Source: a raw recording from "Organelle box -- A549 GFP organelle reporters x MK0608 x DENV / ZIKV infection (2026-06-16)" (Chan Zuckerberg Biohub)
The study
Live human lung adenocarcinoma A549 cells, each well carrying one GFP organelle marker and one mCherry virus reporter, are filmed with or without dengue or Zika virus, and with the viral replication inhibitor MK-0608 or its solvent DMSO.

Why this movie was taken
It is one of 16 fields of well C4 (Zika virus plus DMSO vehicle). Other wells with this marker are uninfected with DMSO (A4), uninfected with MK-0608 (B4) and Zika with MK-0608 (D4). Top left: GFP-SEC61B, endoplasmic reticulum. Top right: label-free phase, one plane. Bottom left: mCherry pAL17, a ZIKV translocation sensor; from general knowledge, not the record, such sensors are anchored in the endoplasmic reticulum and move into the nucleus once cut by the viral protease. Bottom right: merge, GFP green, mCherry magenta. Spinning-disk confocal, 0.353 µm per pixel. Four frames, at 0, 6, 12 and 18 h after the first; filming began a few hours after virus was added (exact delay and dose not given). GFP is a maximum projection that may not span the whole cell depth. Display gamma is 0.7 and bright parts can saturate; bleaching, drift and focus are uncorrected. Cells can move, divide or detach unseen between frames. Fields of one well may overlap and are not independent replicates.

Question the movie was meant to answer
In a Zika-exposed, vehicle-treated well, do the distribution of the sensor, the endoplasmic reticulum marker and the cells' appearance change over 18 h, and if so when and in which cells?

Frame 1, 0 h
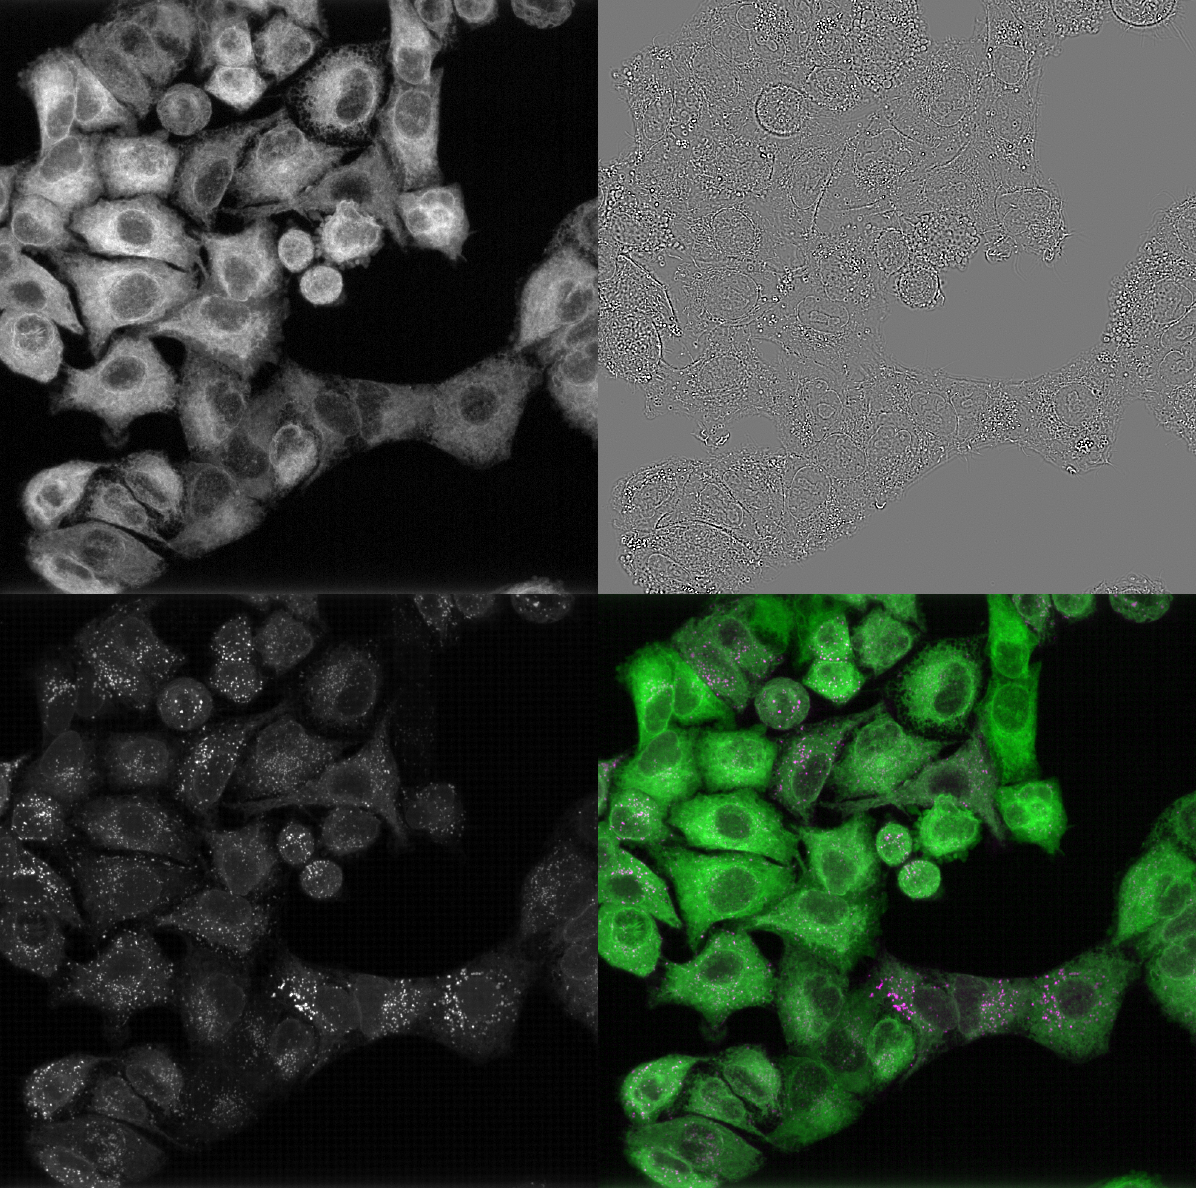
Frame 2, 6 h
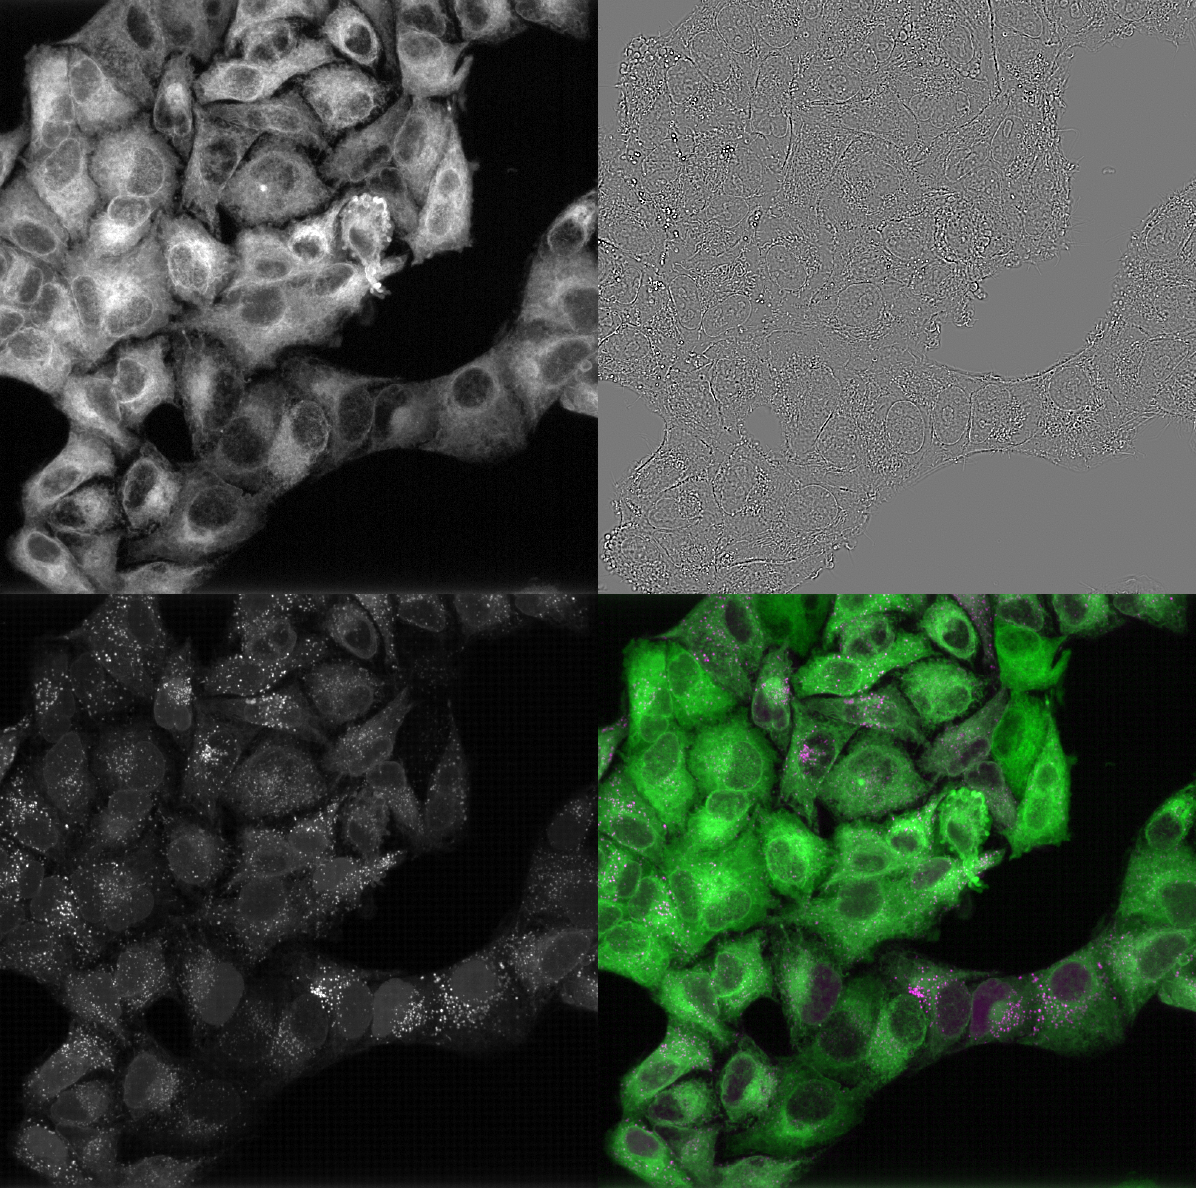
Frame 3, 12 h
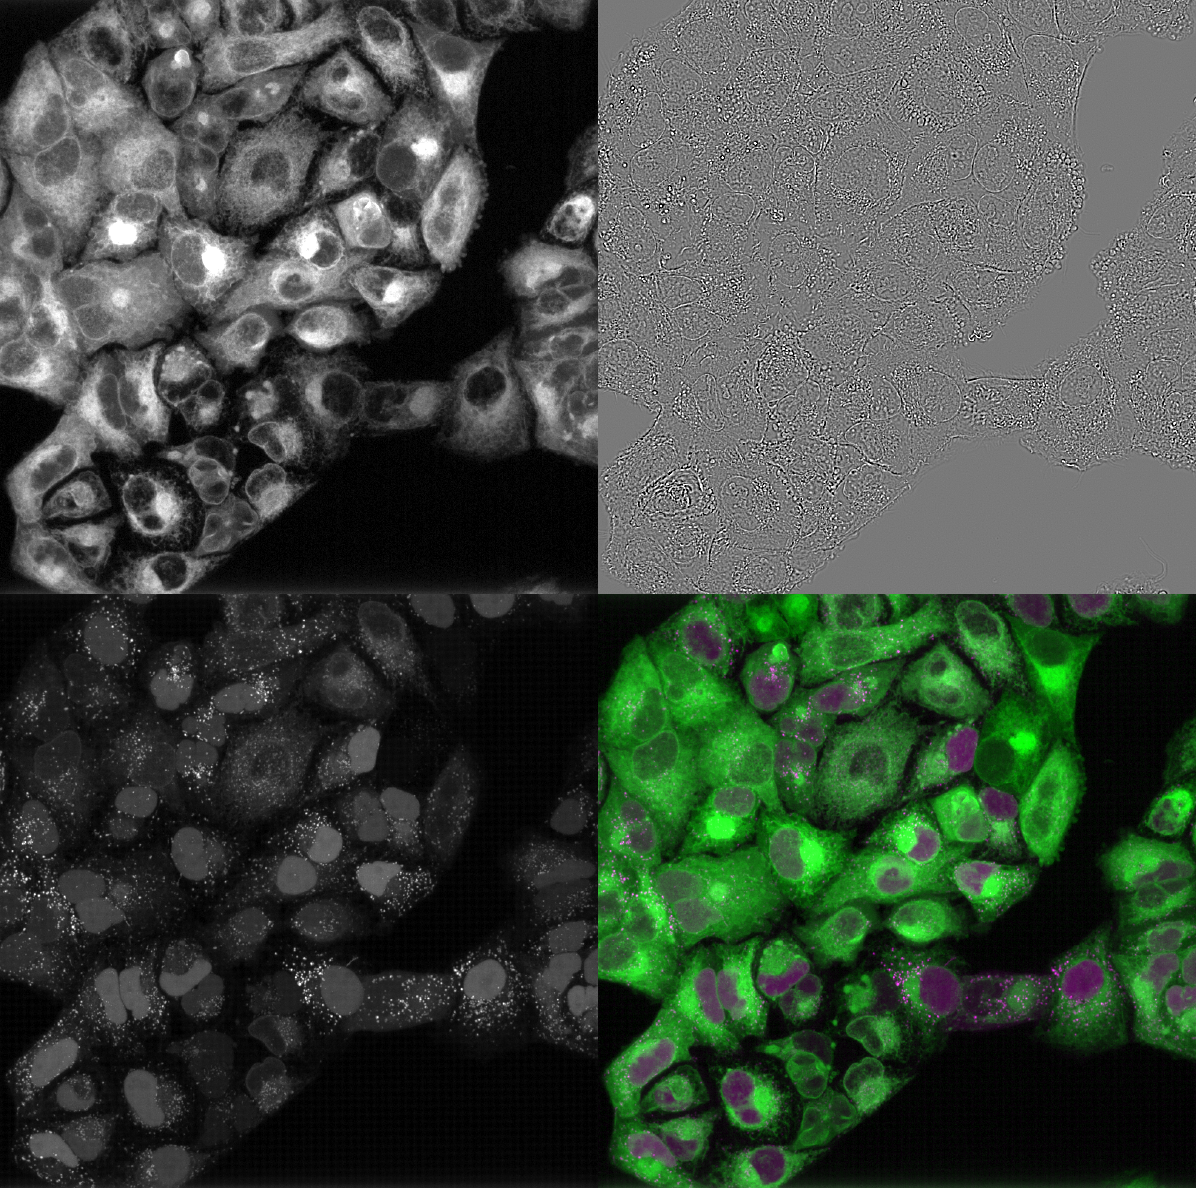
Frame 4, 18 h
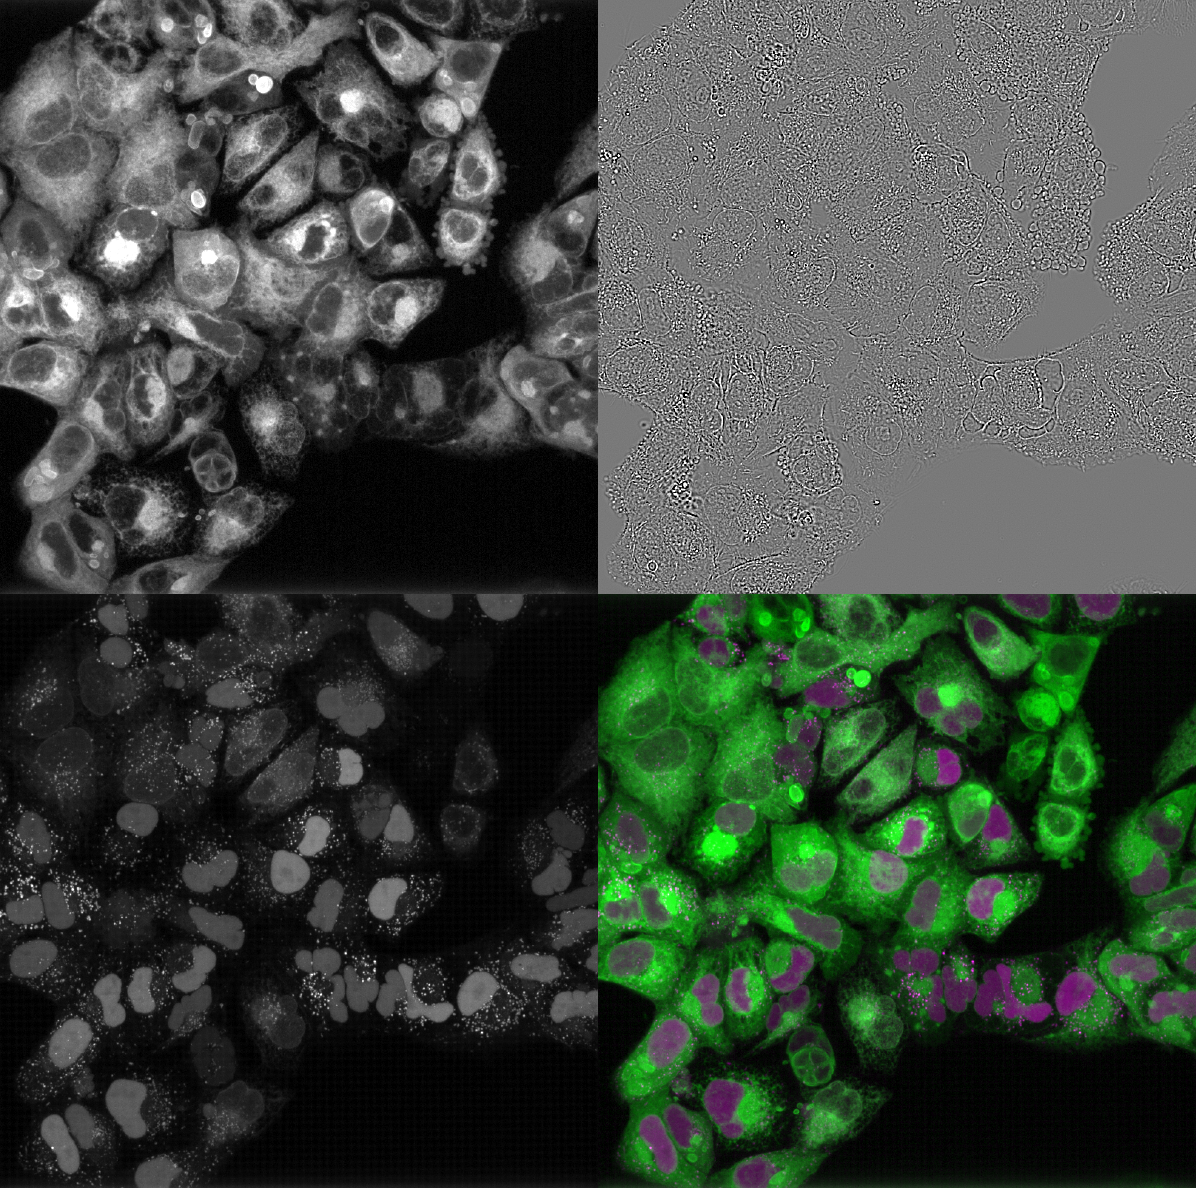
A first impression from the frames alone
Sensor leaves two neighbouring nuclei for one shared compartment, then returns in many nuclear bodies around ER masses. Frames: at 6 h two adjacent bridge nuclei are sensor-filled, one of them indented by compact SEC61B. At 12 h the region between two large intact nuclei has diffuse sensor and no nucleus standing out. At 18 h many sensor-filled, SEC61B-outlined bodies cluster there. Inference: both nuclei may have shared one cytoplasm and lost their barriers together, as when a binucleate or fused infected cell enters mitosis, fails to divide and reforms several nuclei. This would mean a cell with active viral protease can still attempt mitosis, with the ER mass or extra centrosomes perhaps scattering the chromosomes. Fusion of neighbours, or envelope rupture followed by repair, would also fit.

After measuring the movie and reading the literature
A Zika-infected cell probably enters mitosis, releasing its sensor
In one Zika-infected lung cell, an infection sensor that had filled the nucleus later spread through the whole cell without being lost, most likely because the cell had begun to divide; its neighbour's nucleus stayed intact, so two nuclei did not empty into one compartment.

This rests on one clear cell, without a DNA or tubulin marker and with six hours between frames.

In a narrow bridge of Zika-infected cells, one nucleus, indented by a compact ER mass, holds the protease sensor at 6 h (31.6 against 7.5 in cytoplasm). At 12 h the sensor is spread through that cell while the nuclei on either side stay filled (40 against 4, and 47 against 4). The total around the cell is unchanged (86,153 and 86,944), so the sensor was redistributed, not lost. At 18 h a row of sensor-filled, ER-outlined bodies occupies the area.

The first reader saw two nuclei emptying into a shared compartment. That is not supported. The left neighbour can be followed by position, puncta and brightness; it moves slightly and doubles in brightness. One of the two nuclei emptied.

The label-free channel suggests why. At 12 h the nuclear outline is gone and short rods lie in a horseshoe around an ER-poor zone, beside the still compact ER mass. Texture there (SD 45) exceeds the neighbouring nuclei (25) and approaches a plain mitotic cell in another field (50). By itself this number does not decide: 5 of 198 filled-nucleus sites reach it, two of them in this field. Shape, ER exclusion and release together favour entry into mitosis (0.8) over envelope rupture or death. The cell is flat rather than rounded, which counts against it.

Repetition is weak. Three more Zika fields of the same well give no clear case and one possible one, in C_4_11, whose phase texture is ordinary (35.9) and which may be dying. Twelve other automatically flagged sites, inspected by eye, gave no clear mitosis; 19 were not inspected. Uninfected cells do not fill their nuclei with sensor, so they cannot test release.

The outcome is unresolved. At least four ER masses and unequal sensor in touching bodies (46 against 73) suggest several cells. Lobed and multinucleate cells occur in the uninfected field too. Failed division, and any effect of the ER mass on chromosomes, are untested.

GFP is a maximum projection and the red projection is not stated, so overlap can merge or split bodies at 18 h and blur the ER-poor zone. It would not easily move sensor out of one nucleus between two intact ones. Six-hour sampling hides the event itself.

No paper accompanies the record. Nearest is PMC5180086, live abnormal mitoses in Zika-infected neural progenitor cultures. Release of a soluble nuclear protein at mitosis is expected. What remains new is one probable case with a compact ER mass, and a caution that a nuclear sensor can look negative during division.

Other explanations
1. Two nuclei of a binucleate or fused cell emptying together. Against: A stays a distinct, brightening nucleus, and A and B already differ at 6 h (18 vs 32). 0.03.
2. Interphase envelope rupture and repair. For: ER mass indents the nucleus at 6 h, total sensor conserved, flat cell. Against: outline gone, rods. 0.1.
3. Dying cell. For: blebbing cells in this well do show diffuse sensor. Against: B has no blebs, intact edges and ER network, total sensor conserved, filled bodies there at 18 h. 0.05.
4. Focus or overlap. Against: sharp ER strands, neighbours in focus. 0.02.
5. For the 18 h cluster only: several cells with lobed nuclei crowded together rather than one multinucleate cell. For: at least four ER masses, sensor 46 vs 73 in touching bodies. 0.65.

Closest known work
All opened as passages, not in full.
PMC5180086 (nearest): Zika-infected human neural progenitor cultures filmed every 10 min with H2B-mCherry; cells divide, with more multipolar spindles, laggards, micronuclei and polyploidy. Same: cells in infected cultures enter mitosis, often abnormally. Differs: cell type, DNA marker, no protease sensor or ER marker.
PMC5303270: virus marker 4G2 in mitotic cells (HeLa and others), extra centriolar foci. Differs: immunofluorescence, no sensor.
PMC8699624: compact Zika ER viroplasm in SNB19; the few mitotic cells seen had normal bipolar spindles and cytokinesis.
PMC9640912: ER-anchored, NS2B3-cleaved NLS sensor with ER marker, dengue in U2OS, 20 min frames. Passages found do not mention sensor return to cytoplasm at division.
PMC10754076: live merging of Zika ER clusters into a perinuclear mass; word search returned no mitosis or division passage.
Left as new: one live cell with sensor already nuclear and a compact ER mass that probably enters mitosis.

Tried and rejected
Two-nucleus release: rejected by following A. Assigning 18 h bodies to B by summed sensor (B at 12 h about 80,000; L 80,347; b4+b5 about 86,000; b1-b3 about 68,000): ambiguous. Phase SD as a mitosis test: not specific. Main 18 h (120,320): diffuse dim sensor but no chromosome texture and granular, bleb-like phase; not counted. C_4_11 12 h (165,415): dark hole, possibly a vacuole; not counted. Automatic search for emptied nuclei: mostly movement, puncta and dying cells.

